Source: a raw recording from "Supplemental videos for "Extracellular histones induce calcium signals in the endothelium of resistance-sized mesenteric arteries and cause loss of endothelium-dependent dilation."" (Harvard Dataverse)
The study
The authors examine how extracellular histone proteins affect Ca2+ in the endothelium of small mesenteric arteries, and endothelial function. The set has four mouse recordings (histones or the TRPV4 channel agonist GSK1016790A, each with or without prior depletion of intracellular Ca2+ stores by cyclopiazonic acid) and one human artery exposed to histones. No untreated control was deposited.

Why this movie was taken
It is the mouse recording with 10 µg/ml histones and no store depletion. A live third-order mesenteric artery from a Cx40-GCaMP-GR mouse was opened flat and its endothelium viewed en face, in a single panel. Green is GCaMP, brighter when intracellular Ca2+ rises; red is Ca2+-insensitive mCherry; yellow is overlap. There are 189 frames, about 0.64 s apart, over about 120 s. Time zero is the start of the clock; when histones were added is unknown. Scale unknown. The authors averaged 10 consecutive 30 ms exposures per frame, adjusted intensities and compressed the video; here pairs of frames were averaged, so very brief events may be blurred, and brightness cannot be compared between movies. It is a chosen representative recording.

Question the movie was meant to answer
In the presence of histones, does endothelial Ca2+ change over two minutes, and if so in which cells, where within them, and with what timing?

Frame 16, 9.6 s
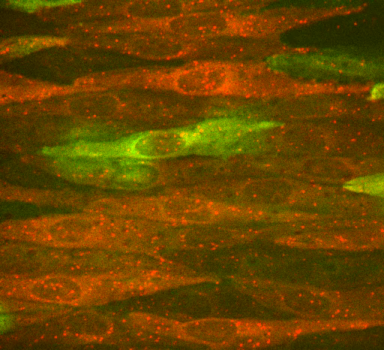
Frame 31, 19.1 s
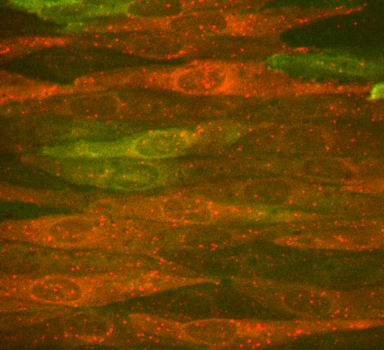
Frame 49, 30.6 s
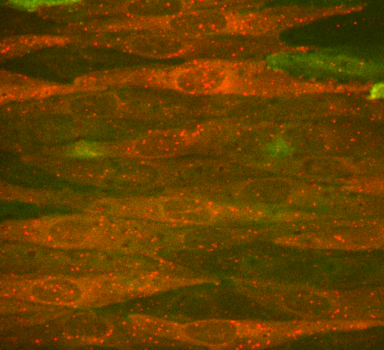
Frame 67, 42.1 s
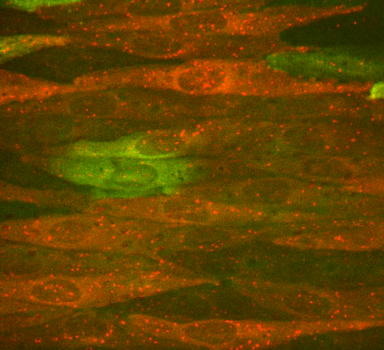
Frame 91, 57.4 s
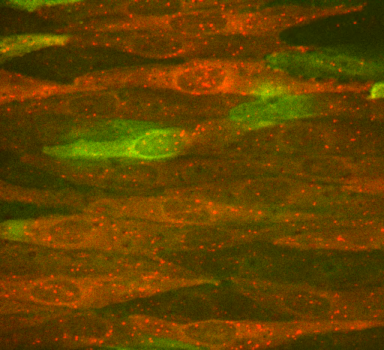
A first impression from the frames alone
The leader alternates in four joint firings, and the response looks stronger in one direction. By my note timings, this pair fires together four times: central first (about 5-6 s, neighbour by 9.6 s), neighbour first (40 s), central first (56 s, neighbour 58.7 s), neighbour first (100.9 s, central 102.1 s). When the central cell leads, the neighbour carries a wave past its nucleus and along its length (13.4 and 61.3 s). When the neighbour leads, the central cell responds mainly in the arm and border facing it, and its far arm stays low (42.1 and 104.7 s). The order and extent are seen in the frames. With only four events, alternation could be chance (1 in 8 if the order were random after the first). Inference: the last leader may be the more refractory cell, so the other reaches threshold first. Coupling or sensitivity could also be unequal, for example because the central far arm needs a stronger trigger. Unequal sensor level could mimic a weak response.

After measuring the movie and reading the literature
Two artery cells swap lead, without proven turn-taking
Two touching artery-lining cells lit up with calcium together in four large events, either cell could go first, and one cell filled completely only when it led, but in those two events its far end also lit from the other side, so a true one-way difference is not shown.

What counts most against the claim comes first. The tests it needs (triggering each cell in turn, blocking communication, many pairs, an untreated control) cannot be run on these data. The two tests that could be run came out mixed: a fifth, weak event breaks the alternation, and the two events that fill C completely are confounded.

Two touching endothelial cells, a central spindle cell (C) and its lower neighbour (N), fire together in four large events in a mouse mesenteric artery exposed to histones. C leads the first and third by one or more frames at every threshold, N leads the fourth, and N leads the second by half a frame or less, from a patch straddling the border. So either cell can lead, and the four large events do read C, N, C, N. A weak fifth event at frame 174 is again N before C, by 1.6-1.8 frames; it fills only 4-8% of each cell and may be judged not comparable. A third cell or patch coincides with the leader in events three and four, and precedes it in event five. One in eight was already weak evidence for turn-taking; it is now weaker.

The difference in extent is real in these four events. Scaled pixel by pixel, N fills 97-100% in 4 of 4. C fills 100% in the 2 that it leads and 46-47% in the 2 that it follows, its far right arm 3% and 1%. Sensor level does not explain this. N's full filling is not general: the border puff and event five filled 7% and 4% of it.

The cause is untested. In event one C's right arm started by itself, and two fronts met at the nucleus; in event three a front did cross the nucleus, but the far tip was already bright, perhaps from the overlying upper-right cell. Right-end activity was thus present in 2 of 2 C-led events and 0 of 2 N-led ones. In event one C's own left focus also stalled for five frames while the nucleus stayed dark. C was already partly raised before both weak responses. One other pair shows a swap of lead with a partly filled follower.

The best explanation, about 65%, is multiple start sites, local recruitment and occasional stalling. Unequal excitability, incomplete recovery and shared drive remain open.

No other movie gave a comparable pair. Compression and 0.64 s frames could blur the second event, not the others. The source paper could not be read. The nearest paper opened, PMC3531288, already has endothelial waves limited by refractoriness; what remains new is one pair whose leader changes.

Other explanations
1. Unequal excitability or coupling between the cells. For: as follower N filled 1.00 and 0.98, C 0.46 and 0.47. Against: 2 events per direction, confounded with right-end activity and with C's state. About 15%.
2. C not recovered. For: C's nucleus is at 0.37 before E4, and C's left arm at 0.31 before E2, against near zero before E1 and E3, so in 2 of 2 weak C responses C was already raised. Against: C's nucleus was at baseline (0.02) before E2, yet reached only 0.64; E3 was full 47 s after E1, E4 weak 47 s after E3 (E3 was longer). About 20% as main cause of the weak C responses; can combine with the best explanation.
3. True alternation, the last leader being the more refractory. For: 4 of 4 large events alternate (1 in 8 by chance). Against: E2 order unresolved, weak E5 is N again, third cells coincide with or precede the leader in E3-E5. About 7%.
4. Shared drive to both cells rather than transmission. For: E2 starts as one straddling patch; N has its own site in E1. Against: orderly spread along shared borders. About 15%.
5. Optical overlap. Can explain the C border onset in E2 and perhaps C's right tip in E3; cannot explain C's nucleus in E2.
Rivals can overlap; figures do not sum to 100%.

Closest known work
Nearest: PMC3531288 (opened, passages): Ca2+ pulses along chains of human endothelial cells; refractoriness (about 30 s in the model; no second response in under 17 s) stops pulses crossing. Same: endothelial waves between neighbours, limited by recovery. Differs: mechanical stimulation in culture, no repeated swaps within one pair. What is left as new is only a description of one pair whose leader changes.
PMC12243451 (opened, passages): regenerative IP3-evoked waves between cells of intact artery endothelium, proposed not to need gap-junction diffusion. Differs: uncaged IP3, no leader order in passages read.
PMC9328419 (opened, passages): mesenteric endothelial waves beginning as local subcellular events. Differs: drug study.
PMC5226819 (opened, passages): model where the most sensitive cells initiate and gradually take the lead. Differs: predicts a settled leader.
PMC6180170 (opened, passages): hepatocyte causal links not uniformly directed.
PMC12338662 (opened, passages): later histone work citing the source; subcellular hot spots, heterogeneous cells.
PMC7139994 (opened, passages): local and large endothelial events in carotid.

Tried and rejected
Unequal sensor level: rejected by per-pixel scaling; resting green similar, C 65, N 62. Threshold choice: order holds from 0.05 to 0.3 except E2 at 0.05. Repeats, saturation: none important. Block alternation against shuffle: uninformative. Earlier readings of mine now dropped: that C's left arm stalls at f176-189 independently of N (N leads E5), that the focus lasting to about f66 is a stall (it is residual), and that E3 fills the far arm from the left only. A check failed with a script error and was rerun as a check. Searches for swapped leaders or asymmetric pairs found no direct match.
Processing: the movie is compressed, and averaging to 0.64 s frames could hide or reverse an order of one frame or less (E2). It cannot make the lags of several frames in E1, E3 and E4 or the missing far arm. Single chosen recording of 120 s: the sequence is an excerpt, and events before or after could change the order.

